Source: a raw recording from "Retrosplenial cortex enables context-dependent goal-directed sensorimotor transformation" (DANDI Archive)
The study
Thirsty head-fixed mice lick for water after a 3 ms whisker deflection, rewarded only during one of two background noises, or after a 10 ms tone, always rewarded. The authors ask how context changes cortical activity flow from sensation to movement.

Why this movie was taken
It is one of many sessions, here combining imaging with laser silencing of one site per trial (VGAT-ChR2, inferred). Awake mouse PB187, left dorsal cortex through the skull, widefield jRGECO1a (brighter: more population calcium; single cells unresolved). Anterior right, lateral up, midline at bottom; top right is outside the brain. Four 5 s rewarded-context (pink noise) trials are joined, so the picture jumps every 5 s. Stimulus and 1 s laser start together: 1.0 s whisker, laser x 49%, y 74%, lick ~1.5 s, water; 6.0 s no stimulus, laser off the left edge (control), no lick response; 11.0 s tone, laser 83%, 46%, lick ~11.5 s, water; 16.0 s whisker, laser 27%, 31%, lick ~16.7 s, water. Each frame averages 5 raw frames (0.1 s). dF/F minus each pixel's 25th percentile, -3.5% (black) to +8.4% (white); pixels 27.8 µm. Blood volume and movement can alter brightness; a bright spot under the laser is a light artefact.

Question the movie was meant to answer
Where and when does cortical fluorescence change around stimulus, laser and licking, and does this differ between trials?

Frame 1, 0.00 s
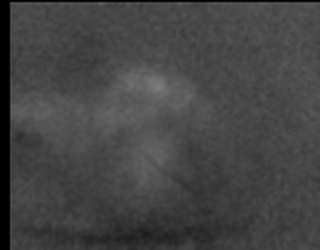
Here the left dorsal cortex is seen through the skull of an awake, thirsty mouse. jRGECO1a reports pooled calcium, and so roughly the summed activity of many neurons and their processes, delayed by the sensor's kinetics. From other work, a whisker deflection first excites whisker somatosensory cortex, in the posterior-lateral part of this view. Activity then spreads to secondary somatosensory and whisker motor cortex, and to frontal and tongue-jaw motor areas when the mouse licks (PMC8285666). A tone enters through auditory cortex and may recruit the same licking circuits. Blue light should drive ChR2 in VGAT-positive inhibitory neurons, which suppress nearby pyramidal cells, testing whether each site is needed to turn sensation into licking.

One second before the whisker stimulus and laser, the cortex is awake but without a widespread response. Most of it sits near its own baseline, while a lateral central patch is raised by roughly 2%, with weaker elevations posteriorly and medially. The patch lies between the whisker and tongue-jaw maps, so it is probably face somatosensory cortex. This uneven activity is probably spontaneous or tied to small movements such as whisking, though blood flow could contribute. The strip along the midline is below baseline, where large vessels make a blood-volume effect likely, so it need not mean neuronal silence.

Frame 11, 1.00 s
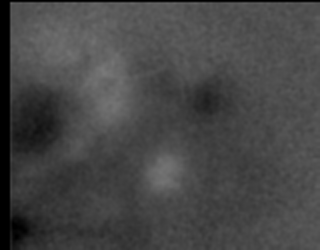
Before any stimulus arrives, a wave of spontaneous population activity rises and subsides across the sensorimotor cortex. The lateral central patch, between the whisker and tongue-jaw maps and so probably face cortex, climbs to roughly 4% by 0.3 s, and by 0.5 s activity has spread anteriorly and medially. Small self-generated movements could drive this, but none can be seen here. From about 0.7 s the patch collapses, leaving parts of it below baseline by 0.8 s. Posterior, probably visual, cortex drops between 0.5 and 0.7 s and is near -2% by 1.0 s. Reduced firing after the active phase is a likely cause; the speed makes blood volume alone less likely.

The whisker stimulus and laser therefore meet a shifting cortex. In the first tenth of a second the anterior-lateral, tongue-jaw region falls from about 0.5 to -1%, whereas a small focus at whisker somatosensory cortex keeps its level and now stands about 1.5% above its surroundings. That local contrast could be the first whisker response, although falling neighbours create part of it. The compact medial spot near the laser site is probably at least partly light artefact; a weaker patch lay just lateral to it at 0.8 s.

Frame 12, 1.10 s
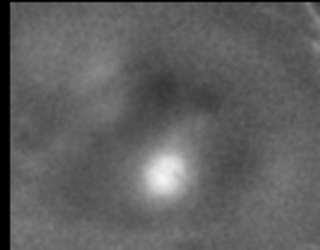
The cortex is now about 0.1 s into the whisker stimulus and laser, and the strongest change is not a sensory wave but a broad, rapid rise. Posterior, probably visual, cortex recovers from about -2% to near +1%, with retrosplenial and frontal cortex rising by 1-2%. A small stimulus-triggered movement or arousal change could drive this; a bright line flickering at the brain's edge hints at brain movement.

The whisker response is at most small. Whisker somatosensory cortex remains about 1% above its immediate surroundings, and the secondary somatosensory area next to it rises slightly, to about 2.5%. A similar small contrast follows whisker deflections in other recordings of this mouse, so a weak response riding on larger background activity is plausible.

The medial spot at the laser site climbs to roughly 7-8%. This is probably mainly light artefact, since blue light photoswitches jRGECO1a and brightens it without calcium (PMC13167472), so it hides whether pyramidal cells there are silenced. Its faint anterior-lateral extension could be scattered light or real activity.

Cortex lateral to the laser site stays about 1% below baseline while most areas rise. Recruited inhibition could contribute, but the decline there began earlier.

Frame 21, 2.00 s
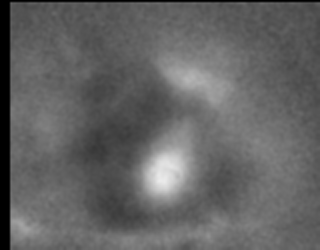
The cortex now shifts from sensation to licking. By 1.2-1.3 s most of it is rising together: frontal, midline and also posterior, probably visual, cortex reach about 2-3%, as expected if the cue triggers movement or arousal. Only a weak, compact spot of about 3% remains posterior-laterally, at the border of secondary somatosensory and auditory cortex.

The anterior-lateral patch joins within this rise, from baseline at 1.0 s to about 2.5% at 1.2 s and 5% at 1.4 s, before the lick at about 1.5 s, with a fainter arc into frontal cortex. It lies next to tongue-jaw somatosensory cortex and probably helps to prepare and start the lick, peaking near 5.5% at 1.6 s. Its persistence near 4% to 2.0 s, as the frontal arc fades, fits continued licking with tongue and water feedback.

Cortex posterior and lateral to the laser, including whisker somatosensory cortex, instead falls to about -1.5 to -2%, deepest around 1.6-1.9 s. Inhibition spread or lost excitatory input is likely; photoinhibition is known to reach 1 mm or more beyond the light (PMC6892606). Later blood-volume changes may add. The laser spot saturates, then weakens, so local silencing remains unreadable. Even so, the mouse licked, so light at this medial site did not block the response.

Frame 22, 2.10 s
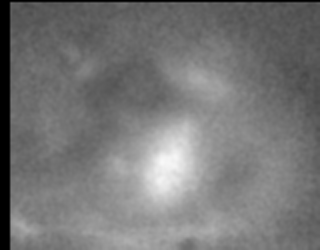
The cortex around the laser site is probably released from suppression as the 1 s light ends. Medial and parietal cortex posterior to the site jumps within 0.1 s from around baseline to roughly 3% above it, and whisker somatosensory cortex, about -0.7% at 1.9 s, returns to +1.4%. Once ChR2 stops driving the inhibitory neurons, pyramidal cells escape suppression and can fire above baseline for hundreds of milliseconds, as measured in other photoinhibition experiments (PMC6892606). This rapid reversal supports inhibition, more than slow blood volume, as a contributor to the earlier dip. However, medial frontal cortex, far from the light, also rises by about 2%, so movement, licking or reward probably adds to a wider activation.

The bright site itself enlarges and stretches anterior-laterally, with a faint separate spot posterior to it. Direct laser light should be fading, so the growth is better explained by real activity; jRGECO1a recovering from photoswitching may still add to the core.

The anterior-lateral, probable tongue-jaw patch does not strengthen, so the rise is not simply a stronger licking signal. A small posterior-lateral spot also brightens, at the border of secondary somatosensory and auditory cortex, but it remains weak.

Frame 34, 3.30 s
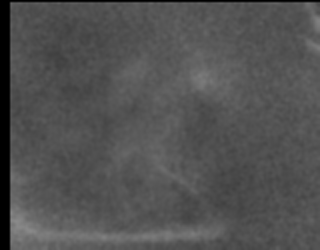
The medial cortex around the former laser site stays active for about 0.7 s after the light ends, then quiets. Its activity first spreads posteriorly and laterally into a wedge, and the core brightens again at 2.6-2.7 s to roughly 7%. Direct laser light, photoswitching recovery or slow sensor decay alone should not produce this spread and second rise, so real activity is likely. A single brief rebound burst also seems insufficient. Limb and trunk movement is a good candidate: in a recording of this mouse without any laser, the same medial cortex dips and rises again about 1.6 s after the whisker deflection. Recurrent firing after release from inhibition may add to it. The signal drops from 2.8 s and is near baseline by 3.3 s.

The probable tongue-jaw patch has shrunk to a small, weak spot by 2.3 s, so licking-related drive is probably waning. The posterior-lateral strip instead strengthens until 2.7 s. It lies between secondary somatosensory and auditory cortex, too late for the 3 ms deflection; self-generated whisking or self-made sounds could explain it. By 3.3 s, a midline band and a thin medial line remain, probably vessels carrying a slower blood-volume signal.

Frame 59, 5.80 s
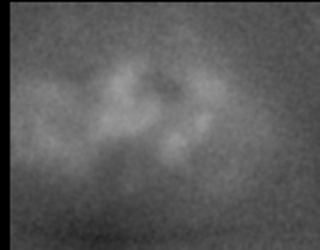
The sensorimotor cortex falls quiet as the first trial ends, in steps. The lateral central patch and the anterior-lateral, probable tongue-jaw spot rise modestly, to about 2.5%, at 3.4-3.8 s. Frontal cortex then sinks to about -2.5% at 4.3 s, lateral patches briefly recover at 4.5 s, and by 4.7-4.9 s a deeper trough of about -3.5% is centred on tongue-jaw sensorimotor cortex. Posterior, probably visual, cortex stays slightly raised, so this is not a global dimming. Reduced firing as licking stops is plausible. The midline stays brighter than the cortex beside it, which supports its vascular reading, although it falls with that cortex by 4.9 s.

The recording joins a new trial at 5.0 s. With posterior cortex already raised, a burst spreads through the sensorimotor areas, and by 5.4 s the lateral central patch, between the whisker and tongue-jaw maps, reaches roughly 7%, with weaker anterior, posterior and medial activity. No stimulus or laser is present, so it is internally generated or movement-linked, like the wave before the first whisker stimulus. By 5.8 s the activity has fragmented, and part of its former core is down to about 1%, consistent with reduced firing after strong activity.

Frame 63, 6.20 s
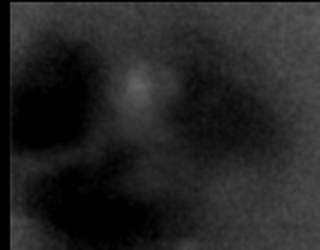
The cortex swings into a deep, widespread trough after its spontaneous burst, with no stimulus given. The swing starts in front: at 5.9 s, before the control laser, the lateral central core and the tongue-jaw region fall below baseline, leaving a short active band just posterior. Two neighbouring spots reignite laterally to about 3-4% at 6.0 s, then fade, and frontal-central cortex sinks to about -2.5% by 6.2 s. This part is probably a spontaneous pause.

Posterior, probably visual, cortex behaves differently. It is still slightly raised at 6.0 s, drops to about -2% at 6.1 s, just after the control laser starts, and is below -3.5% by 6.2 s. Medial posterior cortex, perhaps retrosplenial, follows, separated by a less negative strip. Light from the off-edge control site probably drives inhibitory neurons here: in other recordings of this mouse, control light in trials without stimulus or lick produces the same posterior fall at the same delay, and a calcium-insensitive animal does not show it. A similar, shallower dip occurred before the first laser, so spontaneous changes may add to it.

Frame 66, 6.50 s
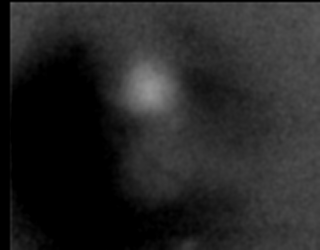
The lateral cortex escapes the trough with a brief, focal burst, while posterior cortex drops out again. By 6.3 s, a patch overlapping the reignited spots reaches about 6%, with a weak partner in medial frontal cortex, between whisker motor and anterolateral motor areas. Connected face sensory and motor areas may be firing together during a self-generated movement. No stimulus was given and no lick response was recorded, so this pattern need not signal a decision to lick. The frontal partner is gone by 6.4 s; the lateral patch falls to about 1%, then recovers to about 3% by 6.5 s.

Posterior cortex partly recovers, then plunges below -3.5% within 0.1 s as its lateral and medial troughs merge. The control laser is still on, so light-driven inhibition may set this low state, with network fluctuations carrying the cortex briefly out of it and back. Such abrupt falls are near what jRGECO1a can report, as its half-decay is about 110-180 ms in transgenic lines and nearer 390 ms after viral expression (PMC6181368). A small contribution from brain movement cannot be excluded.

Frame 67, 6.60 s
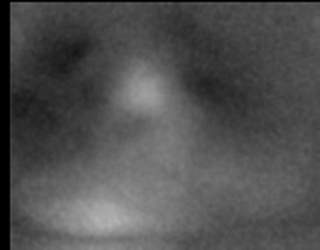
The posterior cortex reverses abruptly from its trough, and its medial part, probably retrosplenial and adjoining medial visual cortex, now leads with a strong rise. This area goes from below -3.5% to about 4-5% within 0.1 s, in a band parallel to the midline. A weaker rise, roughly 1-2%, extends through the medial and central cortex toward frontal areas. Posterior-lateral cortex recovers too but remains below baseline, so the regions do not rebound equally.

Many neurons probably fire together after a shared pause, perhaps as movement or arousal changes. jRGECO1a rises fast enough to report such a burst. Brain movement could still inflate the swing, but the lateral patch barely changes at about 3-4% and a trough persists just anterior to it, so a uniform brightness shift does not fit. There is no stimulus and the control laser stays on, so the burst is probably internally generated, breaking through whatever inhibition the light imposes on posterior cortex. It also shows how large background fluctuations can be relative to any sensory response.

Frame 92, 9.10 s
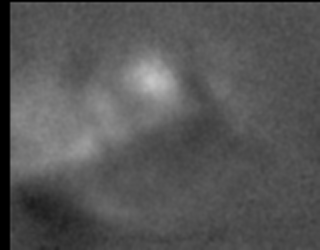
The posterior cortex is driven into another deep trough, which lifts as the control laser ends. By 6.9-7.0 s a large rounded zone at the posterior edge is below -3.5%, and the medial band raised at 6.6 s, just beside it, is back to about -1 to -2%. The zone almost vanishes within 0.1 s of the light going off at 7.0 s; a smaller posterior dip returns at 7.3-7.5 s and is gone by 7.8 s. This timing is best explained by blue light driving ChR2-positive inhibitory neurons in visual cortex, released when it stops. Network pauses probably add the fluctuations and the later dip.

Sensorimotor activity then returns without a stimulus. Lateral cortex at the border of whisker somatosensory cortex reaches nearly 4% at 7.6 s, and an anterior-lateral, perhaps orofacial, patch joins at about 3% by 7.8 s before the anterior area dips by 8.3 s. A second burst reaches nearly 5% in lateral cortex at 8.9 s and collapses at 9.0 s. By 9.1 s posterior cortex is at about 2-3% and the lateral patch near 5%, while a posterior-medial area falls to about -2%. Shifting arousal or whisking could recruit these areas separately.

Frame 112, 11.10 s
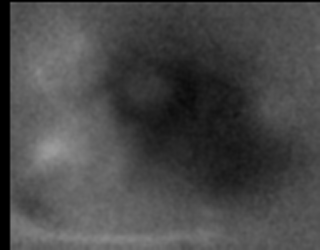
The sensorimotor cortex is in a broad trough just after the tone and frontal laser begin. Central and frontal cortex, centred on tongue-jaw somatosensory cortex, falls to about -2.5 to -3%; the lateral patch core is partly spared. Most of the fall happens within the first 0.1 s. It is off-centre from the laser, and the same region also dipped as the first whisker stimulus arrived, so it is probably a spontaneous or cue-linked pause more than driven inhibition. The anterior-lateral area was near 3% at 10.8 s. The laser site itself is only slightly less negative than its surroundings, so light artefact is much weaker here than in the first trial.

Auditory cortex does the opposite. A small focus rises by about 1.3% in the same first 0.1 s as its neighbours stay level, and remains near 2%, a place and time that fit the tone response.

Earlier, the lateral patch peaked near 6% at 9.2 s, dropped and re-fired to 4.5% by 9.4 s, then reversed to about -2% by 9.8 s, while medial and lateral posterior cortex dipped to about -3% at 9.3 and 9.6 s, with no laser on. The new trial starts at 10.0 s. Posterior cortex now holds a compact 3-4% spot, probably visual.

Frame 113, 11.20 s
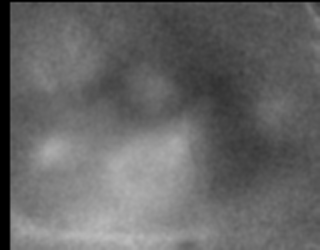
The medial central cortex, probably limb and trunk somatosensory and adjoining parietal cortex, activates abruptly about 0.2 s after the tone. It rises from between roughly -1.5% and +1% to about 4% within 0.1 s, out to the midline. A tone-triggered body movement or postural adjustment could drive this; sounds are known to evoke small, stereotyped movements in mice, some within 50 ms (PMC9905016), and the lick is still about 0.3 s away. A spontaneous rebound is also possible, since similar swings occurred without a stimulus. A thin bright line newly visible at the brain's edge hints at slight brain movement, which may inflate the jump.

Frontal-central cortex recovers only partly, from about -2.5% to near -1%, and remains the lowest region. Laser-driven inhibition may hold it down, although the laser site itself is slightly raised, and light artefact could hide silencing there. The lateral patch recovers to about +1%, while the posterior spot hardly changes. The auditory focus stays near 2% without growing, as a brief response to a 10 ms tone would as it levels off, so the medial rise is not a simple enlargement of the sensory response.

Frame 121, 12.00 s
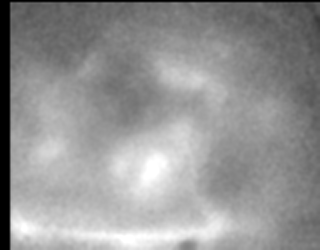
The cortex moves from the tone into licking, and the frontal laser does not stop it. The anterior-lateral patch, probably tongue-jaw sensorimotor cortex, appears faintly at 11.3 s, before the lick at about 11.5 s. It grows to between 5 and 6% by 11.8-12.0 s and sends an arc anteriorly, much as in the first trial, so both cues may recruit the same motor circuit. Continued growth after the lick fits tongue and water feedback.

Nearly the whole cortex joins in. Medial central cortex reaches saturation by 11.9 s, now with no laser there. Since this lies close to the first trial's laser site, some of that earlier bright spot was probably real, perhaps limb or trunk activity accompanying the response. Posterior, probably visual, cortex also climbs, its compact spot reaching about 6% at 11.6 s, as expected if movement or arousal spreads beyond the licking areas.

Frontal cortex rises to about +2 to 4% while the laser is still on, so inhibition does not hold it down broadly; local silencing remains unreadable. The midline brightens strongly from 11.3 s, dims slightly at 11.7 s and returns. A calcium-insensitive fluorophore in another mouse brightens there during licking too, so blood or movement must contribute at the midline, much less so at the medial focus.

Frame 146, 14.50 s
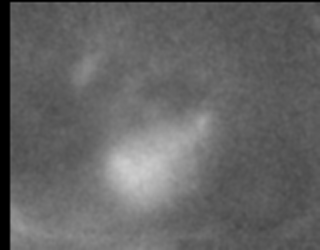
The cortex narrows from broad activation around licking to one sustained focus in medial central cortex, probably limb and trunk sensorimotor cortex. Frontal and posterior activity falls by 12.8 s, and the anterior-lateral, probable tongue-jaw patch, strong until 12.4 s, shrinks to a faint spot, so licking-related drive is probably waning.

The medial focus instead remains near 7-8% until about 14.1 s and is still around 5% at 14.5 s. This outlasts jRGECO1a's decay, so continued firing is likely, perhaps during limb or postural movement. Its peak moves anterior-laterally, then posterior-medially, perhaps as different limb representations are engaged; a small anterior-lateral tip stands out by 14.1 s. With no laser at this site, the similar persistence after the first trial need not have been rebound from inhibition.

Two lateral signals accompany it from about 13 to 14 s. A small spot of 3-4% at whisker somatosensory cortex lies apart from a weak streak farther posterior-lateral, at the border of secondary somatosensory and auditory cortex. Whisking during the same movement could drive both. The midline dims sharply between 12.4 and 12.8 s with the wider cortex, so slow blood volume alone does not explain it.

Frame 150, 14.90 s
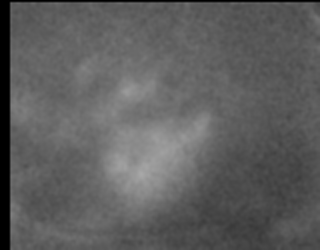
The medial central cortex, probably limb and trunk sensorimotor cortex, finally starts to release the activity it has held since the lick. The focus stays near 5-6% until 14.6 s, then falls to roughly 4% by 14.9 s. A decline of this size over about 0.3 s is compatible with jRGECO1a's own decay, so firing may have dropped quite abruptly. The loss is uneven: the core breaks into weak posterior and medial peaks, while the anterior-lateral ridge keeps more of its signal, so neighbouring body representations probably disengage separately.

As this fades, lateral cortex takes up activity. A faint spot appears by 14.7 s at the anterior-lateral border of whisker somatosensory cortex and becomes a small elongated patch of about 3% by 14.9 s, whereas the posterior-lateral streak, between secondary somatosensory and auditory cortex, weakens. Opposite changes in such close neighbours argue against a shared blood-volume shift. With no stimulus here, a change in self-generated movement, perhaps of the whiskers or face, is a plausible cause.

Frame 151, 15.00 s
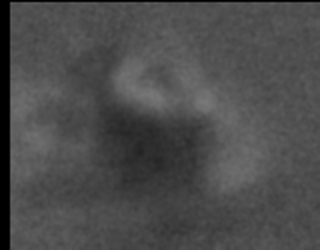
The cortex is now in the fourth trial, which begins at 15.0 s, so the medial focus did not switch off within 0.1 s. Its final decay after the third trial was not recorded here. What can be read is the state of the cortex one second before the next whisker stimulus.

Medial central cortex, probably limb and trunk sensorimotor cortex, is quiet at about -1%, which suggests the mouse has no strong limb or postural drive. Lateral central cortex is mildly active instead, with patches near 2% joined in a broken ring around a less active centre, perhaps neighbouring face representations between the whisker and tongue-jaw maps. A medial frontal patch, between whisker motor and anterolateral motor cortex, is raised to about 1.5%. Lateral and frontal areas were also active together at 6.3 s, so small whisker or face movements may engage both. Posterior, probably visual, cortex is only slightly raised.

The coming laser site, posterior to the lateral patches and at the border of secondary somatosensory and auditory cortex, is near or slightly below baseline, so little activity is visible there before the light.

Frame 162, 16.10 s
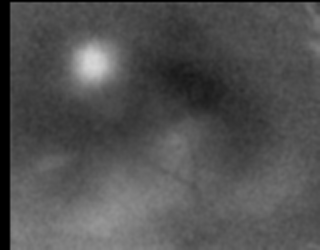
The sensorimotor cortex runs through another spontaneous burst and trough before the whisker stimulus and laser arrive. An anterior-lateral patch at tongue-jaw somatosensory cortex reaches about 4% at 15.4 s. By 15.6 s activity is strongest in lateral central cortex, while posterior, probably visual, cortex rises to about 3%. By 15.9 s the lateral patch has shrunk, and the anterior-lateral area has fallen to about -2.5%, then near -3% at 16.0 s. This trough precedes the light, so driven inhibition did not start it.

At 16.1 s no clear whisker response stands out; whisker somatosensory cortex stays near baseline. The compact spot of about 7% at the laser site, between secondary somatosensory and auditory cortex, is probably mostly light artefact and could hide a response there. The remaining lateral activity is gone, cortex medial to the site drops to about -1%, and posterior cortex falls from above 2% to below baseline over 0.2 s. Recruited inhibition probably contributes, as the fall follows light onset, although the ongoing decline may add to it.

Medial central cortex and a broader posterior-medial area instead rise to roughly 2-3%. A similar medial jump followed the tone, also with a bright brain-edge line, so stimulus-triggered body movement is plausible in both trials, with brain motion possibly inflating the signal.

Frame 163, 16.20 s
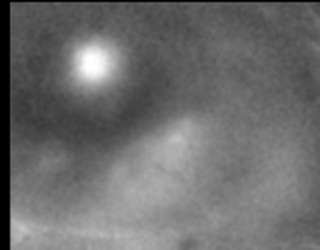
The sensorimotor cortex activates broadly about 0.2 s after the whisker stimulus, still 0.5 s before the lick. Medial central cortex, probably limb and trunk representations, rises from about 2% to 4-5%, with a small anterior-lateral focus. Medial frontal cortex reaches roughly 2%, and the anterior-lateral trough reverses from about -2% to near +1%. The tone trial showed a similar medial jump at this delay, which supports a stimulus-triggered body movement or arousal change rather than a whisker-specific response. A bright line appearing near the posterior midline suggests that brain motion or vessels inflate part of the rise.

Cortex medial to the laser does not join in, staying near -0.5% in a band between the site and the activated medial region. This selective failure to rise makes driven inhibition, or lost excitation from the silenced site, more likely than the simply continuing decline I considered. The laser spot saturates, probably still mainly from light artefact, so silencing at its centre remains unreadable.

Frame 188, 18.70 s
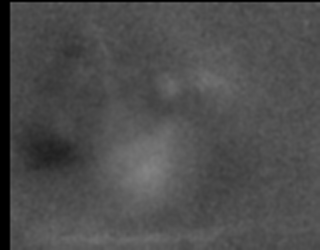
The cortex carries the whisker trial through to licking while a broad area around the laser stays suppressed. Cortex medial and posterior to the site, including whisker somatosensory cortex, sinks to about -2% at 16.6-17.0 s as neighbouring areas rise, returns to baseline at 17.1 s and is about 1% above it by 17.2 s, just as the light ends. This timing strengthens the case for ChR2-driven inhibition and lost local excitation. No strong rebound appears here.

The anterior-lateral, probable tongue-jaw patch rises from 16.2 s, is already about 4% at 16.6 s, just before the lick, and reaches about 6% at 17.2 s with an arc into frontal cortex. Suppression around whisker somatosensory cortex, about 0.2-0.3 s after the stimulus and later, therefore did not block the response; a slightly later lick in one trial proves little.

Activity then contracts to medial central cortex, near 7% at 17.9 s and about 2% by 18.7 s. Three rewarded trials now share this late focus, so body movement explains the first trial better than laser rebound alone. Reward is not required: in another recording of this mouse the focus lasted for seconds after a whisker deflection with neither lick nor water. A posterior, perhaps visual, area dips to about -2% at 18.7 s, well after the light.

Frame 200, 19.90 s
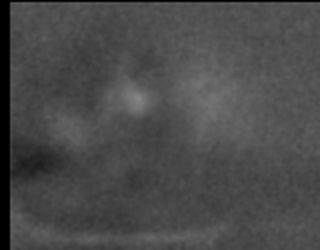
The sensorimotor cortex leaves its lick-linked state and returns to shifting, internally generated activity as the trial ends. The medial central focus, probably limb and trunk cortex, falls from about 2% to baseline by 18.9 s and to nearly -2% at 19.0 s, rebuilds to about 2% by 19.4-19.5 s, then fades again. Intermittent limb or postural movement could re-engage it; brain motion or blood volume may contribute.

By 19.9 s a compact spot of about 2.5% near the anterior edge of whisker somatosensory cortex appears beside a broader anterior patch of about 1.5% at tongue-jaw somatosensory cortex. These are two face representations, so a small face or whisker movement could engage both. The pairing differs from those at 6.3 and 15.0 s, in which the partner lay in medial frontal cortex.

The posterior, probably visual, trough weakens, returns at 19.1 s, disappears by 19.5 s and reaches about -2% again at 19.9 s, while medial posterior cortex dips separately at 18.8 and 19.8 s. With the laser off for nearly 3 s, such modest troughs need no light. They stay well short of the control trial's trough, so light-driven inhibition there remains likely.

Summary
Sensory, motor and association areas of this awake cortex are continuously active, and cue-triggered licking rides on that activity. jRGECO1a reports it as pooled calcium. Without any cue, lateral central cortex, probably face somatosensory, bursts at 0.3, 5.4 and 9.2 s. In the three rewarded trials, an anterior-lateral, probable tongue-jaw area rises 0.2-0.3 s after the cue and before the lick (from 1.2, 11.3, 16.2 s) and sends an arc into frontal cortex. Medial central cortex, probably limb and trunk, jumps 0.1-0.2 s after the tone and the last whisker stimulus. It stays active after licking, until about 2.9 s, beyond 14.9 s and until about 18.7 s, probably reflecting body movement. Laser light suppresses neighbouring cortex: around whisker somatosensory cortex at 16.4-17.0 s, recovering within 0.2 s of light offset, and probably in posterior, visual cortex under the control light at 6.1-7.0 s. ChR2-driven inhibition and lost local excitation probably explain this.

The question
The movie answers this partly. Lick-trial activity is clearest: anterior-lateral and frontal, then medial central, after both whisker and tone (1.2-2.9, 11.3-14.9, 16.2-18.7 s). The trial without stimulus or lick response lacks this sequence but has large swings (5.4-9.4 s). Sensory responses are small beside ongoing activity: a focus in auditory cortex rises about 1.3% in the first 0.1 s after the tone (11.0 s), and whisker somatosensory cortex stands only about 1-1.5% above its surroundings at 1.0-1.1 s. Laser effects are suggestive near the first site (1.5-2.1 s), stronger near the last (16.4-17.2 s) and posteriorly under the control light (6.1-7.1 s), not evident around the frontal site, and unreadable at the spots themselves because of light artefact. No laser blocked licking. With one trial per condition, cue, laser and trial-to-trial variation cannot be separated.

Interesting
1. Medial central activity outlasts the tongue-jaw signal, most clearly at 12.8-14.9 s. It could report posture, limb movement or arousal. Licking and reward are not required, since another recording of this mouse shows it for seconds after a whisker deflection without either. I am confident that it persists, but not of its cause. Paw and body video would test this.

2. The control site may not be neutral. Posterior cortex falls within about 0.1 s of control light and recovers as it ends (6.1-7.1 s), as in other control trials of this mouse, whereas a calcium-insensitive control lacks it. Shallower dips also occur without light (0.5-1.0, 9.6, 19.1-19.9 s). Confidence that light contributes is moderate to high; averaging many control trials, and moving the beam farther away, would test it.

3. Lateral central and medial frontal cortex are active together outside licking (6.3 and 15.0 s), perhaps because face or whisker sensory and motor areas are coupled during small movements. Confidence is low, from two examples; correlating the areas across many trials with whisker and face video would test it.

